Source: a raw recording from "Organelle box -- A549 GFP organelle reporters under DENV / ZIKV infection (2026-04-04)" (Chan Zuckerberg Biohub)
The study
Live human lung adenocarcinoma A549 cells, each well carrying one GFP-tagged organelle marker, were imaged in 3D every 6 h on a spinning-disk confocal under three conditions: uninfected, dengue virus or Zika virus. For this marker there is one well per condition.

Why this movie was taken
It is one of 8 dengue fields (well A2) in a collection made to follow organelles during infection; it was not chosen for what it shows and may be uneventful. Left: GFP-tagged LAMP1, a lysosome marker, as a maximum projection that may not span the whole cell depth (gamma 0.7; brightest parts can saturate). Right: label-free phase of the same field, one plane, reconstructed from brightfield. Five frames at 0, 6, 12, 18 and 24 h after the first frame; virus was added a few hours before filming, dose not given. 0.352 µm per pixel. No channel shows which cells are infected. Cells can move, divide or detach unseen between frames. Bleaching, drift and focus are uncorrected. Contrast is fixed across this marker's movies; fields of one well may overlap and are not independent replicates.

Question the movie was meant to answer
Do the distribution and brightness of LAMP1-GFP, and the cells' shape, number and arrangement, change over 24 h in a dengue-exposed well, and how does this compare with uninfected and Zika wells?

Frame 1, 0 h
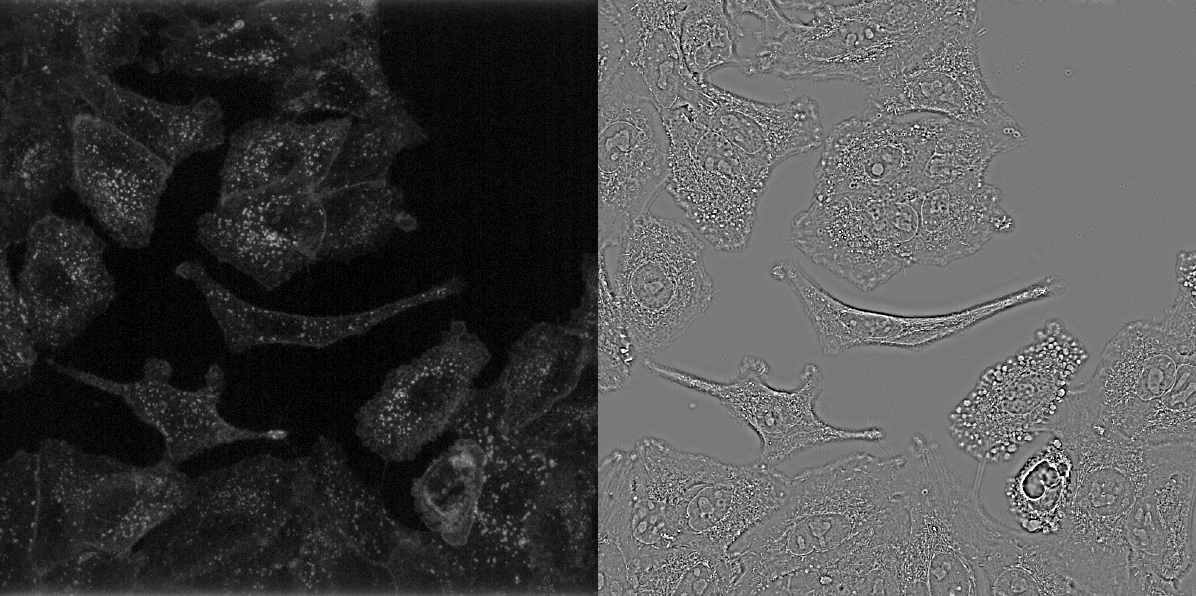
A549 cells are lung epithelial cells that spread flat and join into sheets. Here they form loose islands with bare substrate between them, so they have room to spread and migrate. LAMP1 is a glycoprotein of the late endosome and lysosome membrane, delivered from the Golgi partly by way of the cell surface. Motors carry these organelles along microtubules, dynein toward the nucleus and kinesins outward, so their position reflects transport and nutrient state. In other work, dengue enters by endocytosis, fuses from acidic endosomes, replicates on ER membranes and alters autophagy. The experiment asks whether the lysosomes change as infection proceeds.

Most cells now look well spread, with distinct nuclei and nucleoli. Their LAMP1 sits in many separate puncta, densest beside the nucleus in several island cells, while faint signal along cell borders suggests a plasma membrane pool. Two isolated cells extend long processes, probably migrating or retracting; their puncta are scattered through the body, and one process has a bright LAMP1 tip. One cell is fringed with round blebs or vesicles, and its compact, high-contrast neighbour has more diffuse LAMP1, suggesting stress or death. Neither can be attributed to dengue, since infection is unmarked and virus was added only hours ago.

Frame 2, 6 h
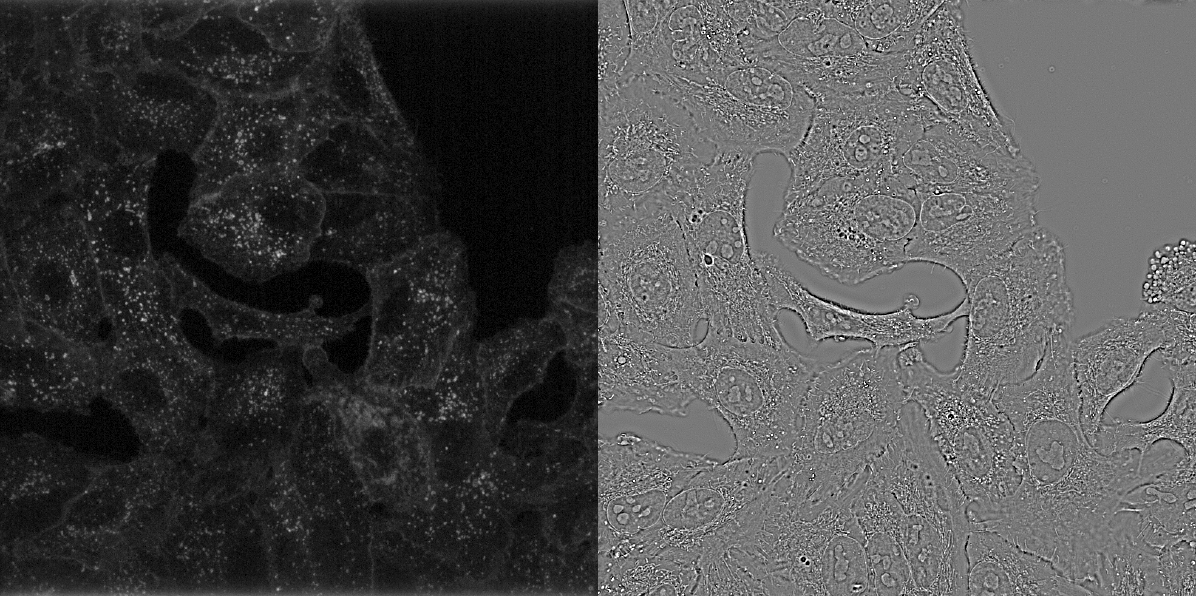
The A549 islands have spread and migrated into one nearly continuous sheet, so bare substrate falls from about a third of the field to under a fifth within 6 h, most of it the large open area outside the sheet. The remaining gaps have smooth, concave edges, probably cortical actomyosin pulling between adhesion points. What is probably the same elongated cell is now shorter and bridges its neighbours, with a small bleb on its free edge, and flat cells occupy the place of the second long-process cell. Crawling and flattening could explain the closure; unseen divisions may have added cells.

LAMP1 remains in separate puncta, still gathered beside the nucleus in the cell above the largest internal gap, so lysosome positioning shows no obvious field-wide shift. Fainter LAMP1 along many borders fits a surface pool.

The compact cell and its blebbing neighbour are no longer recognisable. A spread cell nearby carries diffuse, mesh-like LAMP1 resembling the compact cell's, so that cell may have re-flattened, which weakens my earlier suggestion of death. It lies about as close to where the blebbing cell was, so it could be that cell instead, or a newcomer. A vesicle-fringed cell sits at the field's edge. Islands in two fields of the uninfected well also spread and lose bare substrate over these 6 h, so dengue is not needed to explain the closure.

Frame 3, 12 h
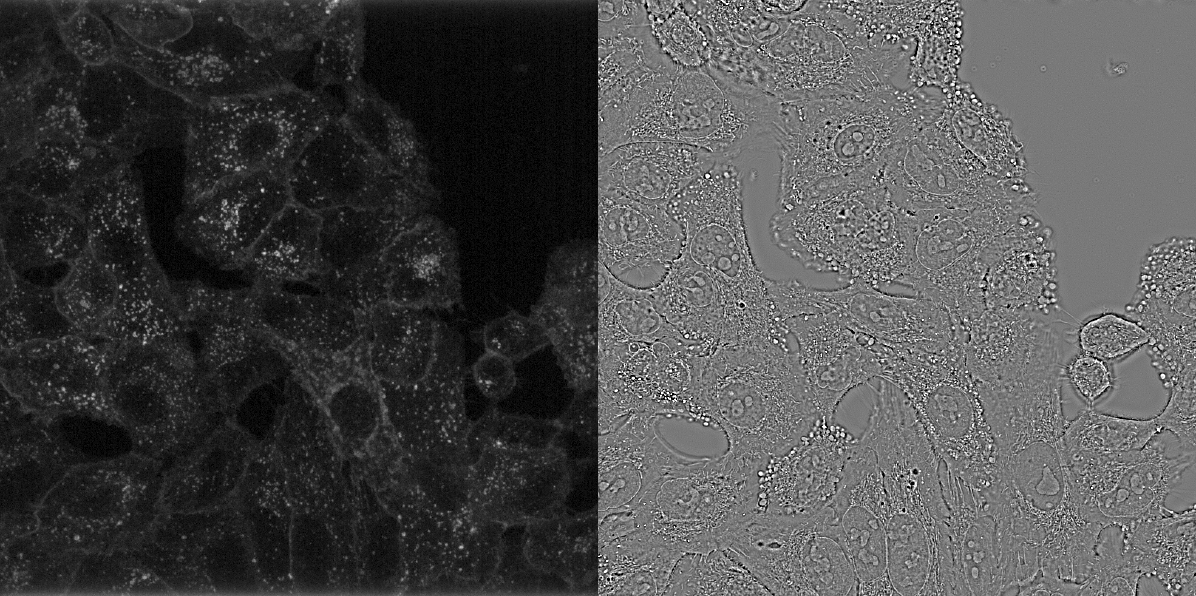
The A549 cells at the sheet's free margins now carry rows of round blebs or vesicles about 2 µm across, while the sheet gains little ground, with bare substrate still about a sixth of the field. At 6 h these fringes were obvious mainly on one cell, but they now also line the open substrate, several internal gaps and a few cell borders. Blebs form where actomyosin-driven pressure lifts membrane off the cortex (PMC3989058), so weakened adhesion or stress could explain them. Dengue is not needed: cells in the uninfected well carry equally heavy fringes at 0, 6 and 12 h. In one of those cells LAMP1 outlines each sphere and the spheres stay packed against the cell, which favours surface blebs over shed vesicles. Nuclei in many fringed cells look intact, so this is not clear apoptosis.

Cells have also filled much of the space around the bridging cell. Beside the right-hand gap, two adjoining small, compact cells with thin retraction fibres sit where one spread cell lay. They are probably new daughters that have not yet re-spread, though retracting cells would look similar.

LAMP1 stays punctate in most cells; one edge cell has a tight juxtanuclear cluster, suggesting dynein-driven gathering. The mesh-like cell persists, its LAMP1 now outlining the nucleus, which fits an ER pool of newly made protein, though nothing here marks the ER.

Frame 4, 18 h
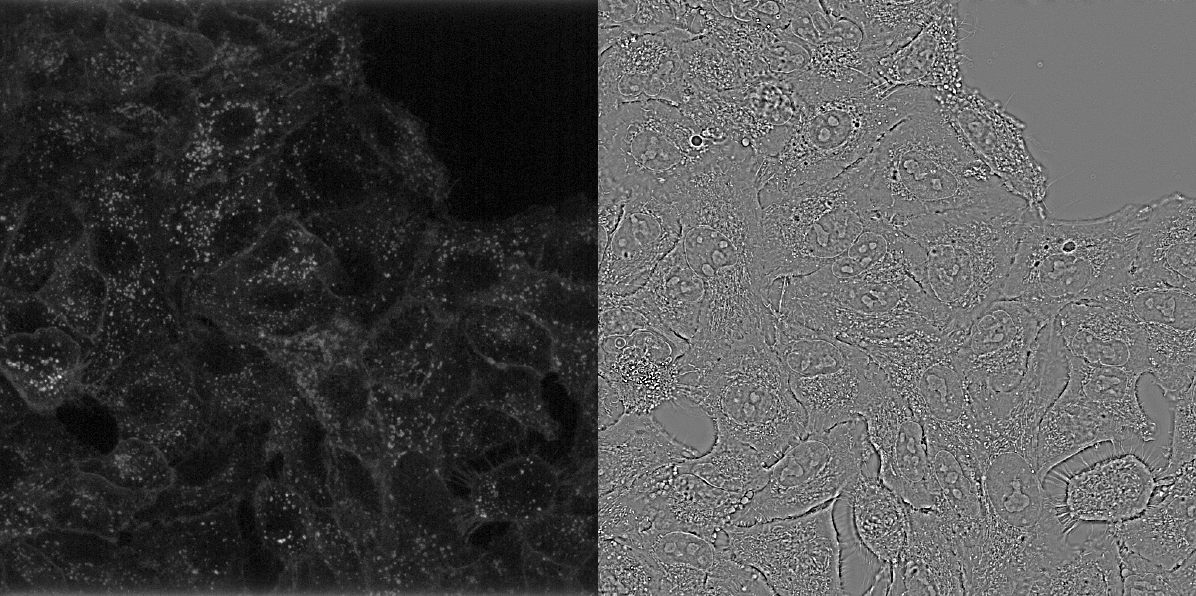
The A549 sheet has resumed spreading: cells have closed the long internal gap and joined across the right-hand channel, leaving a smooth, concave free margin and cutting bare substrate from about 17% to 11% of the field. Most of the blebs lining the edges at 12 h are gone, so the blebbing was largely reversible, or its cells were replaced. Cells probably re-anchored their membrane to the cortex as adhesion and neighbour contacts formed. In the uninfected well, a heavily blebbed cell is likewise replaced by a smooth, flat cell with an intact nucleus between 12 and 18 h. Two flat cells, each with its own nucleus, occupy the place of the two compact cells, where one cell lay at 6 h, which favours division followed by re-spreading.

Elsewhere, several cells pull in. One beside a lower gap leaves retraction fibres that carry faint LAMP1, supporting a surface pool, and another near it narrows beside a fibre-lined gap. They may be rounding for mitosis or losing adhesion; no condensed chromosomes are evident. At the left, what is probably the spread cell with scattered puncta at 12 h has contracted into a granular, compact cell. Its LAMP1 puncta have gathered, and the brightest are about 70% brighter while the field's are unchanged. Lysosome clustering is one reason, and thicker cells also stack lysosomes in projection.

The mesh-like cell's LAMP1 outlines its nucleus less and looks grainier, perhaps as new protein leaves the ER. Most cells keep dispersed puncta, with no obvious field-wide lysosome shift.

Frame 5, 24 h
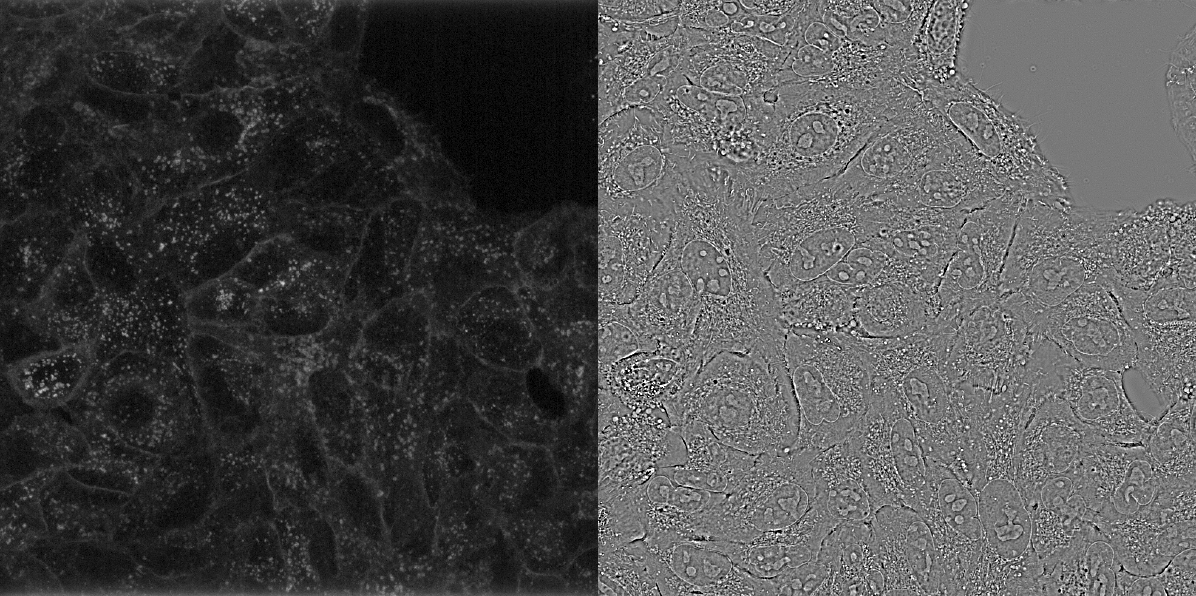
The A549 cells have nearly completed their sheet, spreading across most of the remaining internal gaps while the large open margin shrinks only about a tenth. About twice as many nuclei occupy the field as at 0 h (roughly 30, now nearly 60), so growth and probably immigration have packed the cells. Flat cells occupy the place of the cell that had pulled in on retraction fibres, so it probably re-spread or divided unseen; its lasting detachment now looks less likely. One clear gap, about 90 µm², persists on the right. A cell at the right of the open margin is again fringed with blebs, so blebbing recurs in single cells, but there is no widespread rounding or loss of cells.

LAMP1 traces cell borders somewhat more clearly around the central group, a modest and local change. As cells crowd together, their lateral membranes probably stand taller and the surface pool stacks up in projection, though more LAMP1 at the surface is also possible. One central cell has gathered its lysosomes into a compact cluster, consistent with dynein-driven transport, but most neighbours keep theirs dispersed. The granular cell at the left stays compact and keeps its large, bright puncta, so its state is persistent, perhaps stress. Cells with even brighter clustered LAMP1 also occur in the uninfected well, so this is not a sign of dengue by itself.

Over 24 h, average LAMP1 brightness in the cell-covered area stays within about a tenth of its starting value. Growth toward confluence explains most of the change: two uninfected fields close from about a third bare to under a tenth, just as this one does, so no dengue effect stands out.

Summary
A549 epithelial cells build a sheet by spreading, crawling and adhering to neighbours, while motors position their LAMP1-bearing lysosomes along microtubules. At 0 h the cells formed loose islands, with two elongated cells between them and about a third of the field bare. By 6 h they had joined into a nearly continuous sheet with under a fifth bare, and the remaining gaps had smooth, concave margins that suggest actomyosin tension. At 12 h many margin cells carried rows of blebs and the sheet gained little ground. By 18 h most blebs had gone and the long internal gap had closed, so the cells had largely recovered or been replaced by spreading neighbours. At 24 h about 9% of the field was bare: the large open area and one obvious internal gap. Nuclei roughly doubled, from about 30 to nearly 60. No mitotic figure was caught, but one spread cell at 6 h gave way to two adjoining compact cells at 12 h and two flat cells at 18 h, probably a division.

LAMP1 stayed mainly in separate puncta, gathered beside the nucleus in some cells and dispersed in others. Its outline along cell borders became somewhat clearer around the central group at 24 h, probably because crowded lateral membranes stack in projection.

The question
The cells' arrangement and number changed clearly over 24 h; LAMP1 did not, as a field. Bare substrate fell from about 34% to 19, 17, 11 and 9% at the five times. Elongated shapes gave way to packed ones, with a peak of blebbing at 12 h. More cells came from division, migration or both. Average LAMP1 brightness in the cell-covered area stayed within about 10% of its starting value, although single cells varied. Lysosome position was judged by eye and showed no field-wide shift.

Compared with two uninfected fields, two Zika fields and one more dengue field, nothing here stands out as a dengue effect. The uninfected fields closed from about 33% and 32% bare to 8% and 9%. The Zika fields and the other dengue field started denser, at about 20% bare, and closed fully. Average LAMP1 changed by −13 and +10% in the uninfected fields, by +11 and 0% in Zika, and by −1 and +9% in dengue, so the spread within a well exceeds any difference between wells. Blebbed cells, compact stressed cells and very bright LAMP1 cells all occur without virus. With one well per condition and infection unmarked, a subtle effect, or one confined to infected cells, could be missed.

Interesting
1. Blebs lined free margins at 12 h, mostly disappeared by 18 h, and fringed a margin cell again at 24 h. Uninfected cells bleb as heavily, and in one of them LAMP1 outlines each sphere, so reversible loss of membrane–cortex attachment is likelier than vesicle shedding or infection damage. I am confident of the change and that virus is not required, but not of the trigger. Minute-scale imaging with membrane and actin markers, with and without myosin inhibition, would test it.

2. A cell at the left contracted between 12 and 18 h while its LAMP1 puncta gathered and its brightest puncta became about 70% brighter; it stayed compact and bright at 24 h, assuming it is the same cell. It could have enlarged lysosomes or autolysosomes, perhaps from stress or engulfed debris; cell thickness may contribute. My confidence is moderate. Optical sections, LC3, a pH or protease probe and dengue NS3 staining would help.

3. A probable single cell had mesh-like LAMP1 at 6 and 12 h, which looked grainier at 18 h. New LAMP1 may have moved from ER to lysosomes, but identity is uncertain and confidence low. An ER marker with pulse-labelled LAMP1 and frequent imaging would test this.

